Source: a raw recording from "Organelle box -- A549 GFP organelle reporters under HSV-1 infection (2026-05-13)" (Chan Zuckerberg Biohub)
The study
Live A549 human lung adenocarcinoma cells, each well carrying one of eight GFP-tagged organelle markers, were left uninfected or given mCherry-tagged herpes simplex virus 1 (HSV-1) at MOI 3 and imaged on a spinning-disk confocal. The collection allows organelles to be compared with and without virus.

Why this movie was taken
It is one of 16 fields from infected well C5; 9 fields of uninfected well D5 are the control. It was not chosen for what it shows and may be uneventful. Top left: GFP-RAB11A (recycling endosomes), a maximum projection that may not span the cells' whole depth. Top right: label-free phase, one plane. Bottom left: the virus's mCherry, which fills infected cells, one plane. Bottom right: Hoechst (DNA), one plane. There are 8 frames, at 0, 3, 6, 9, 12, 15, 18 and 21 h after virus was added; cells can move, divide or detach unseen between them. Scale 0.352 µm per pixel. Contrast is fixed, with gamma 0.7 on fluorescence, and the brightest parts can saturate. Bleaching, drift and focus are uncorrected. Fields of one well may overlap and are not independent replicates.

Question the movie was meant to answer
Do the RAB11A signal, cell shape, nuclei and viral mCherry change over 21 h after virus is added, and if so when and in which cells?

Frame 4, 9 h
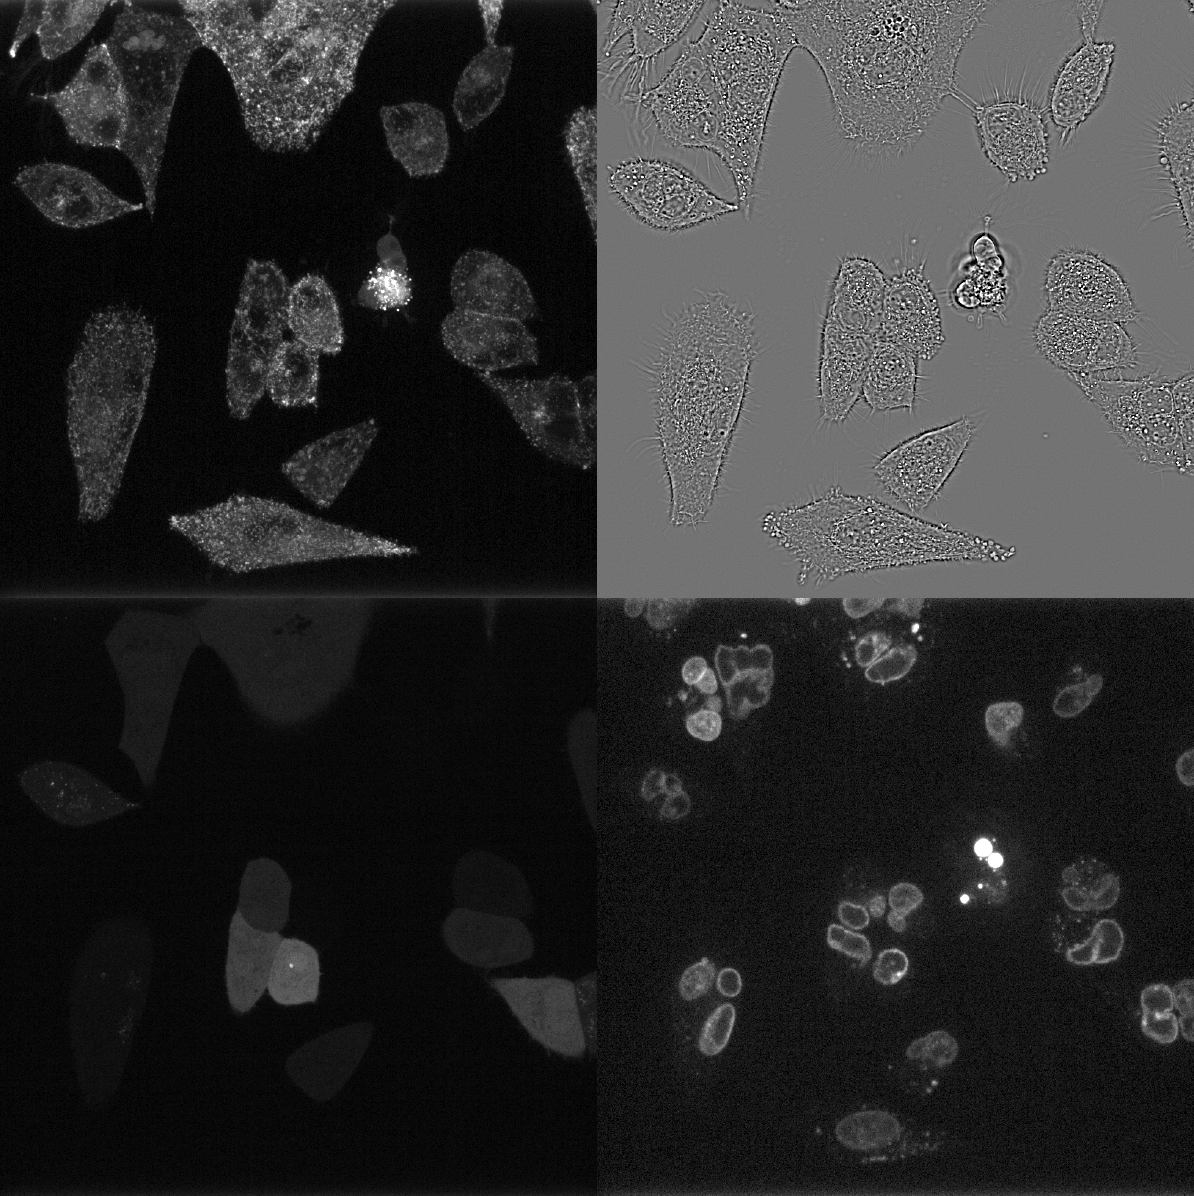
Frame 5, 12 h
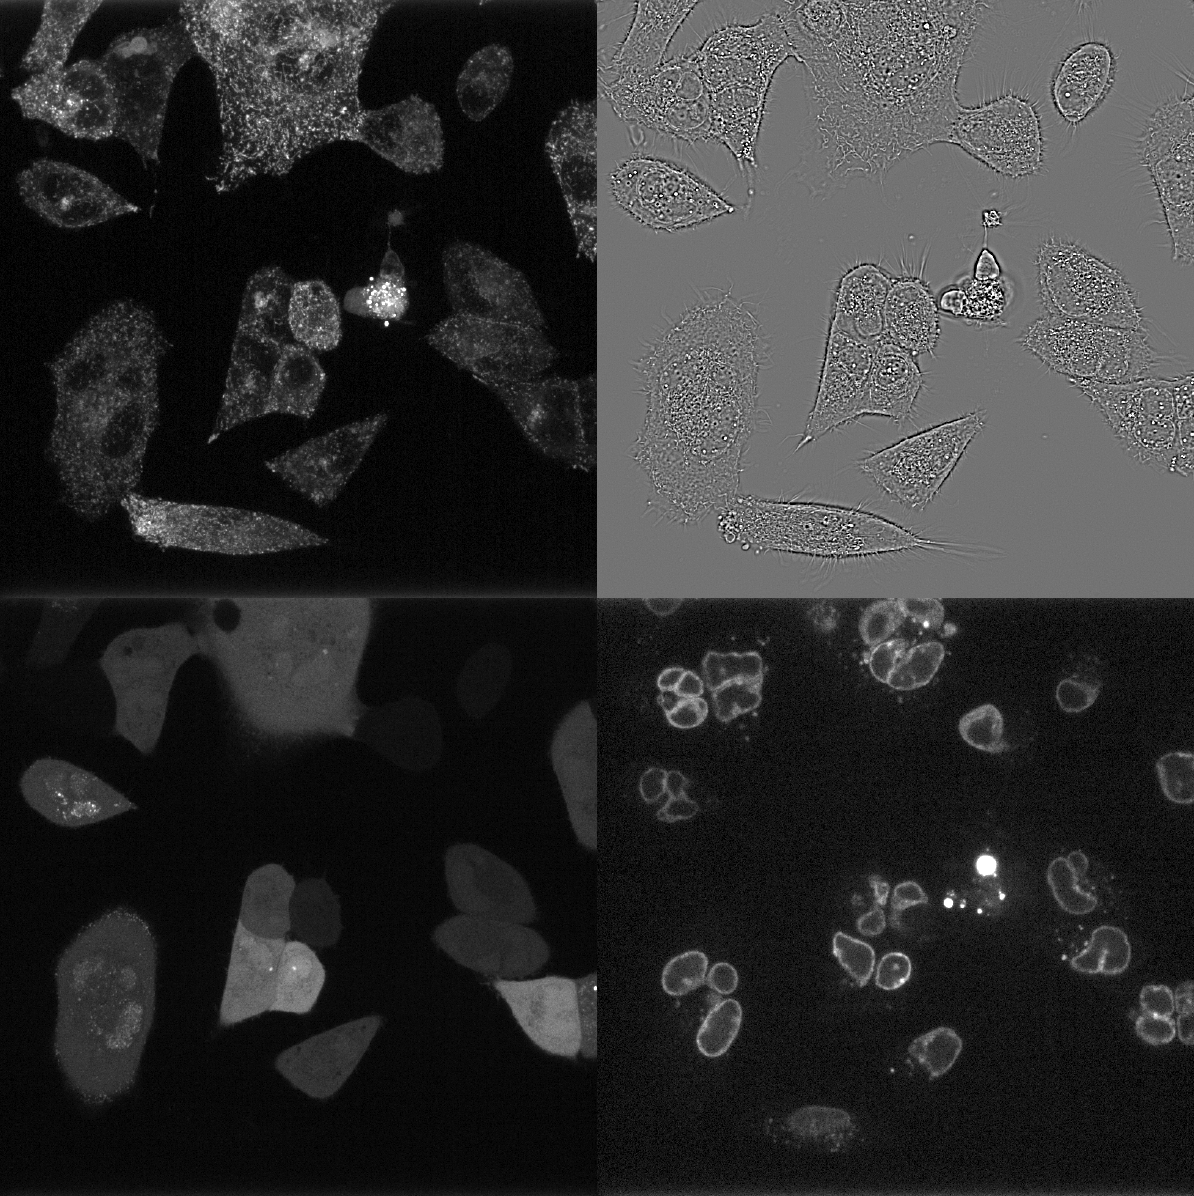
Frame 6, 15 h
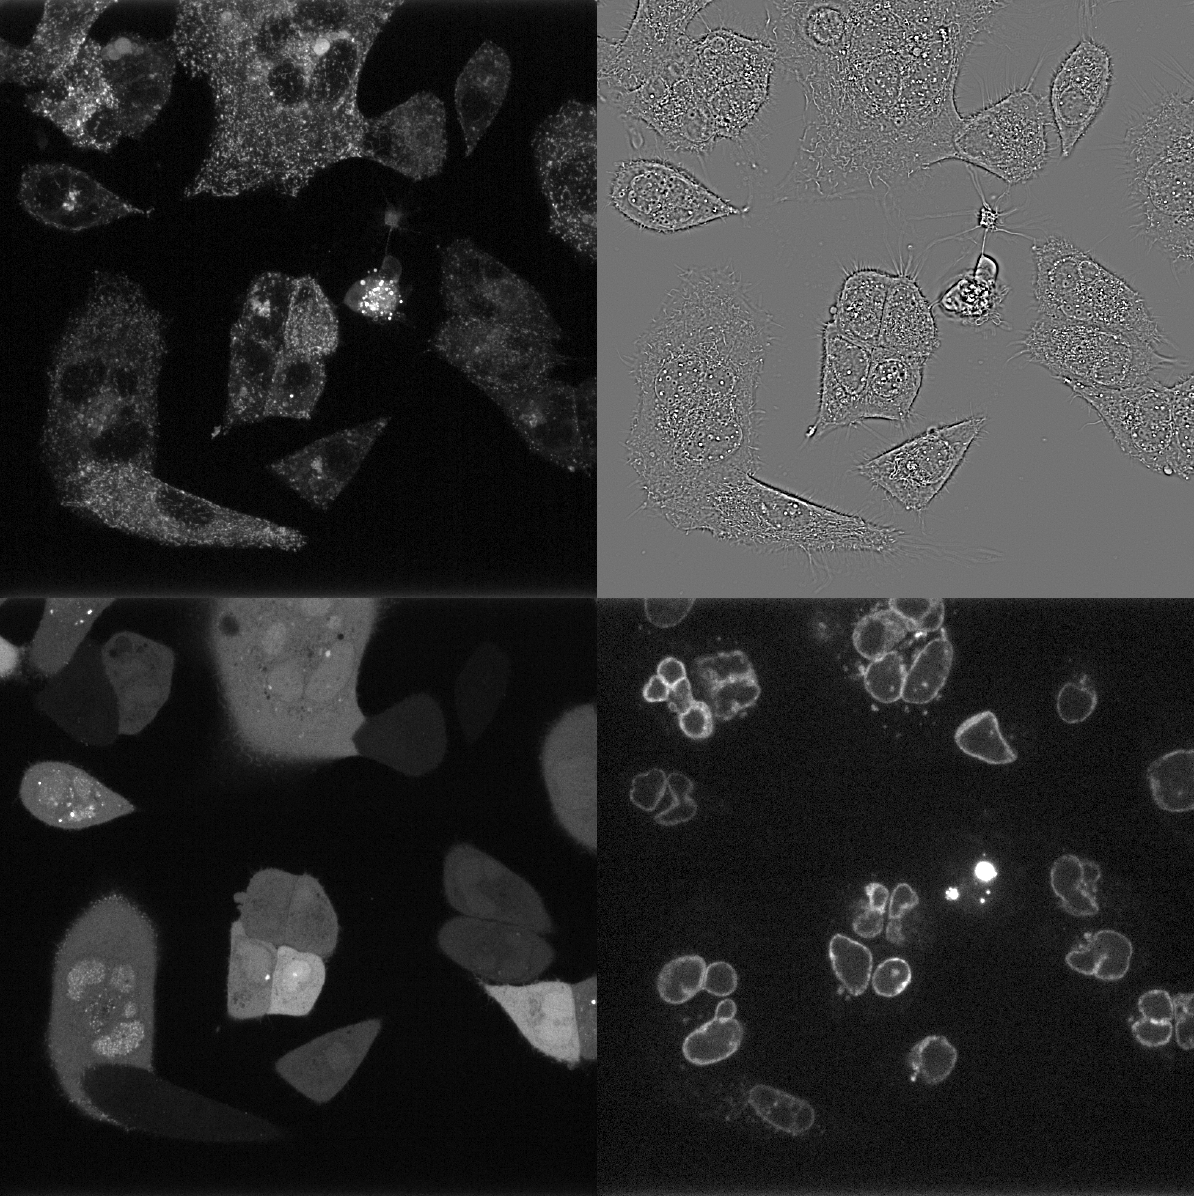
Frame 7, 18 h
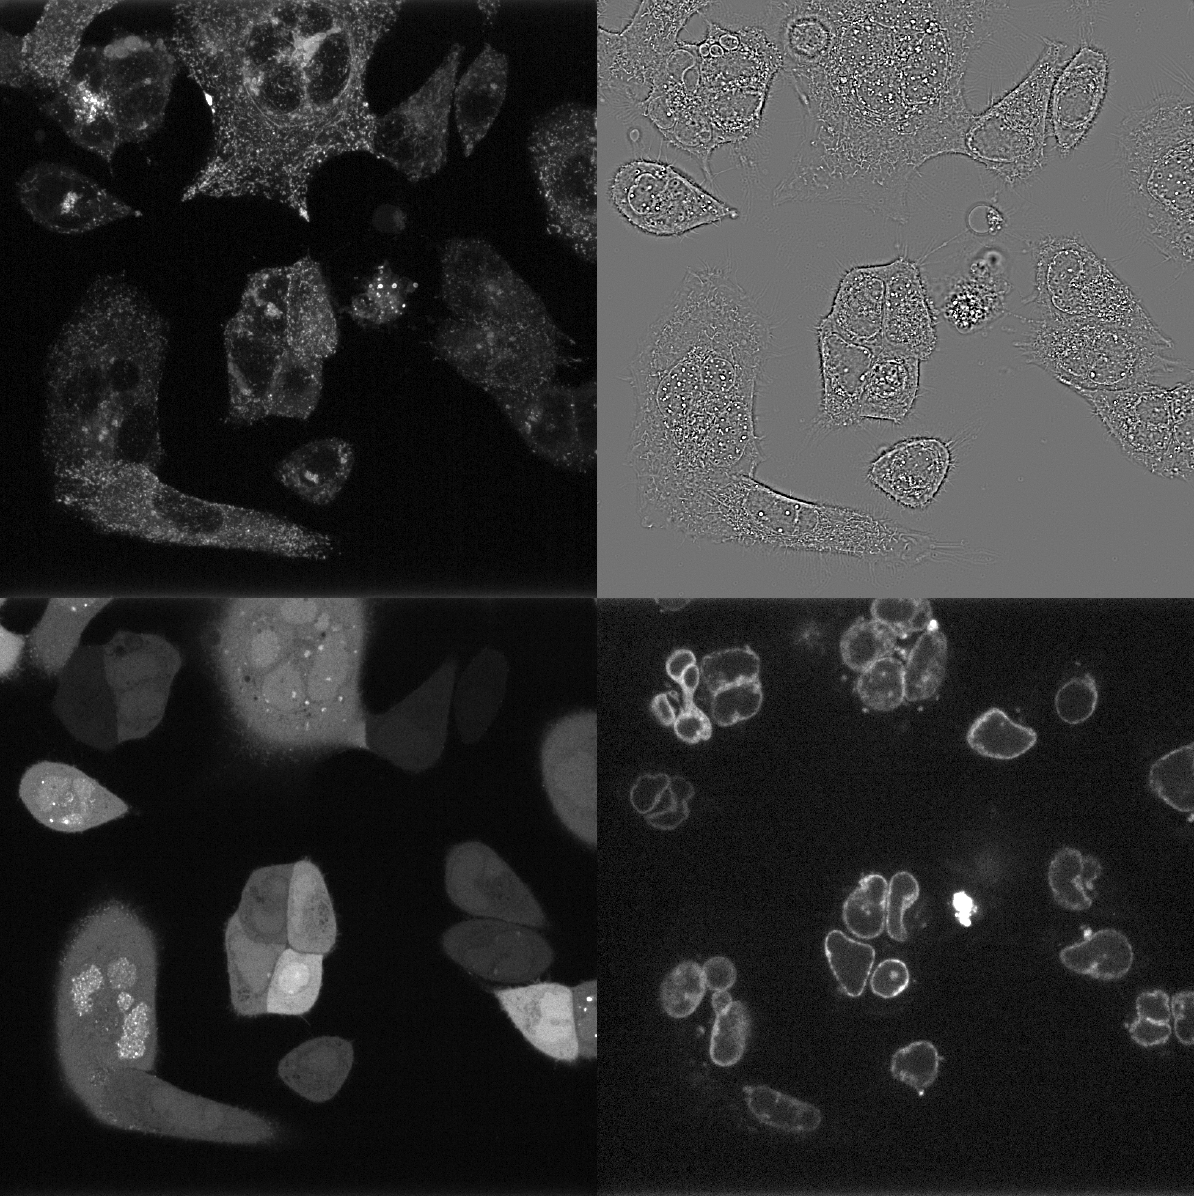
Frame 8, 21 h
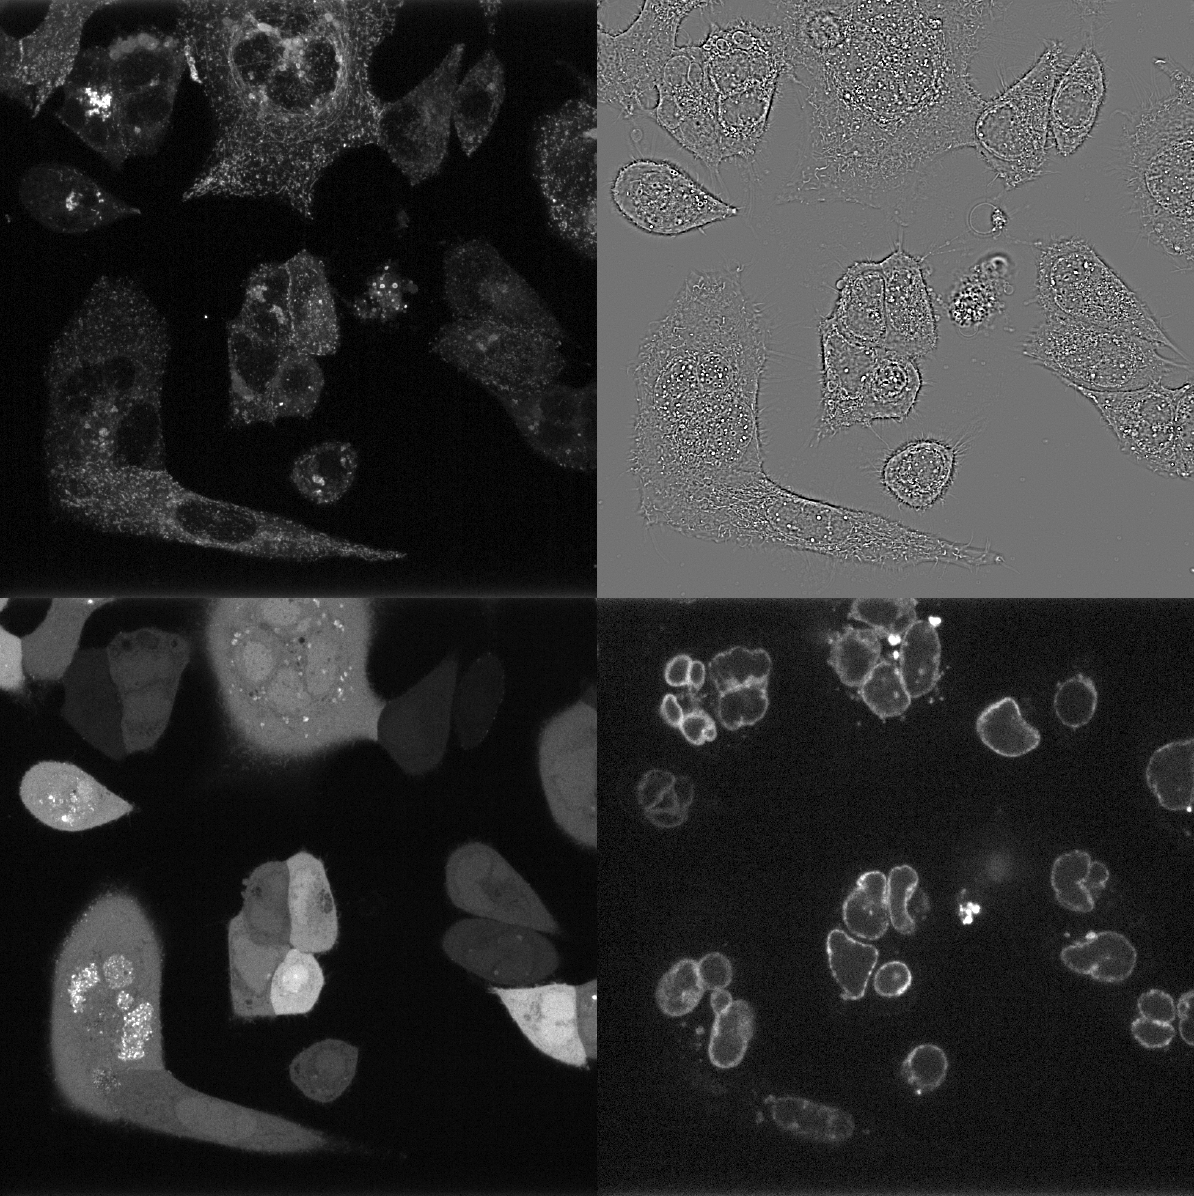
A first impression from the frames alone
Viral mCherry builds dense, coarsening granules inside the nuclei of one cell while brighter neighbours stay mostly smooth. Seen: granules appear by 9 h, when diffuse mCherry is faint, increase at 12 h and by 18-21 h fill several Hoechst-rimmed nuclei. The brighter central and right-edge cells lack this dense granular filling, so reporter level alone does not explain it. Background describes mCherry as a cell filler. Inference: the tagged product may collect on capsid assembly sites, replication compartments or nuclear condensates, or may aggregate; a cell-specific block in nuclear exit could also build granules. A viral genome variant cannot be excluded.

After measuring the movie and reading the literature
Viral red granules fill some infected nuclei
In a minority of herpes-infected cells the virus's red tag gathers into dense bright dots inside the nucleus, while most neighbours, including brighter ones, stay mostly even; the pattern resembles published tagged-capsid viruses, but the tagged protein here was not identified.

The protein carrying mCherry is unnamed, and the tests that would identify the granules (capsid and replication-protein staining, z-stacks, electron microscopy) cannot be run here. What follows is seen unless marked inferred.

HSV-1 assembles capsids in nuclei whose host chromatin is pushed to the rim. In the large left-hand cell, mCherry collects as bright spots inside such Hoechst-rimmed nuclei. Spot-scale variation in the lower nucleus rises from 5 at 9 h to 88 at 21 h, while cytoplasm stays smooth. The spots do not match GFP and slightly avoid Hoechst.

How common is it? At 21 h, 13 of 100 mCherry-positive nuclear regions in four infected fields of one well are densely spotted; 60 of 100 have no detected spot; no region in the one uninfected field is mCherry-positive (0 of 41). In the main field the 3 dense regions of 17 all belong to this cell, so 'one cell' holds there, but dense regions recur in all three other infected fields.

Two brighter regions have 0-3.7 strong spots per 100 um2 against 8.4-13.6, and added spots were recovered there at an absolute threshold. They are smoother, not spot-free: at a lower threshold they have 5.5-7.4. Brightness is not irrelevant: across 100 regions absolute spot density rises with mCherry (rho 0.52), partly a threshold effect, whereas brightness-scaled density does not (rho 0.09, p 0.40).

Coarsening is not supported: width stays 0.87-0.97 um, near the sampling limit. Focus changed at 18-21 h, so late filling is uncertain. mCherry is a single plane, so projection cannot have made the granules, but a smooth nucleus may hide some off-plane.

Granules are not only nuclear. Puncta mark this cell's margin from 12 h, and one clear cell in C_5_14 has internal clusters and a punctate rim with little diffuse mCherry.

Inferred: a tagged structural protein, most plausibly VP26, at about 60%. The nearest paper opened, PMC3432071, shows grainy and aggregated nuclei with fluorescent VP26, varying with tag, cell type and time; its aggregates often lacked capsids. Against this, most regions here are not dense, whereas almost 90% of Vero nuclei held many capsids by 8 h in the untagged virus. Infection stage, another tagged viral protein, and mixed reporter forms remain open; the last rests on one clear cell.

The pattern is real and repeats within a well, but is known in kind; what is left is a live A549 record and a caution about using mCherry level as a plain infection readout.

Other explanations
Mechanisms overlap, so likelihoods do not sum to 1.
1. Infection stage or viral load alone, about 35%. For: absolute spot density rises with nuclear mCherry (rho 0.52); stages vary widely at MOI 3. Against: one cell bright at 9 h is still mostly smooth at 21 h; scaled density shows no significant correlation.
2. Two sources of red signal (free mCherry plus a structural fusion, or a mixed or recombined stock), about 20%. For: mostly diffuse, mixed and one puncta-dominant cell in the same field. Against: only one clear puncta-dominant cell, possibly leaky late (GFP 142 at 6 h to 54 at 21 h); one fusion can be diffuse or assembled.
3. Replication-compartment marking, a tegument tag, or nonviral mCherry condensates, about 25%. For: C-shaped nuclear filling. Against: margin puncta, if virions, favour a virion protein.
4. Cell-specific block in nuclear exit, about 10%. Margin puncta argue against a complete block; a partial one is untested.
5. Display, clipping, bleed-through or noise as the source, below 3%. Focus affects apparent growth and smoothness, not existence.
6. Nuclear number as cause: not counted. By eye, granules occur in cells with few and many nuclei.

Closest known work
Nearest: PMC3432071 (passages opened), fluorescent VP26 HSV-1 strains. Nuclei scored none/single/grainy/aggregated at 4-12 h; aggregates hold capsid proteins but often no capsids and depend on tag, cell type and time. Same: grainy and aggregated nuclear signal, cell-to-cell variation. Differs: known tag, mainly fixed cells, no A549 found in the passages read. Left as new: only a same-cell 3-hourly record in A549 with an unidentified tag, a descriptive addition.
PMC8673650 (passages opened): live spinning-disk HSV-1 VP26-mCherry with Hoechst in Vero at 4, 8, 12 h; capsids concentrate in chromatin-poor regions. Same colour, stain and localisation; higher resolution; the passages read do not compare smooth with granular neighbours.
PMC4664988 (passages opened): review; VP26 is the commonest capsid tag, incorporation varies, disadvantageous inserts can be lost by recombination. Background for the mixed-stock rival.
PMC7948757 (passages opened): HSV-1 stages differ between cells at one time and MOI 3; reporters are ICP0 and gC, not capsid.
PMC2913958 and PMC5977239 (abstract/opening only): VP26-mutant capsid aggregation in nuclei; VP26-mNeonGreen HSV-2.

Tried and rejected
Could the data handling create it? mCherry is one plane, not a projection or average, so granules are not stacked from other planes, though axial blur remains; resizing and gamma alter apparent size and contrast (gamma inverted before measuring). A single plane can miss granules in a 'smooth' nucleus, and 3 h gaps hide onset and exchange. Bleed-through and hidden bright-cell spots were tested and rejected as the main cause. Coarsening rejected at this resolution.
Global Hoechst thresholding merged nuclei; a check replaced it by watershed, and my earlier use of a check is withdrawn. Watershed still merges some nuclei and includes cytoplasm of small rounded cells; the C_5_10 nuclei with large bright bodies score just under the density cut-off, so 13 of 100 depends on that cut-off. Single-cell values rest on hand ellipses. Searches for a dataset paper and mixed-stock precedents found no match.

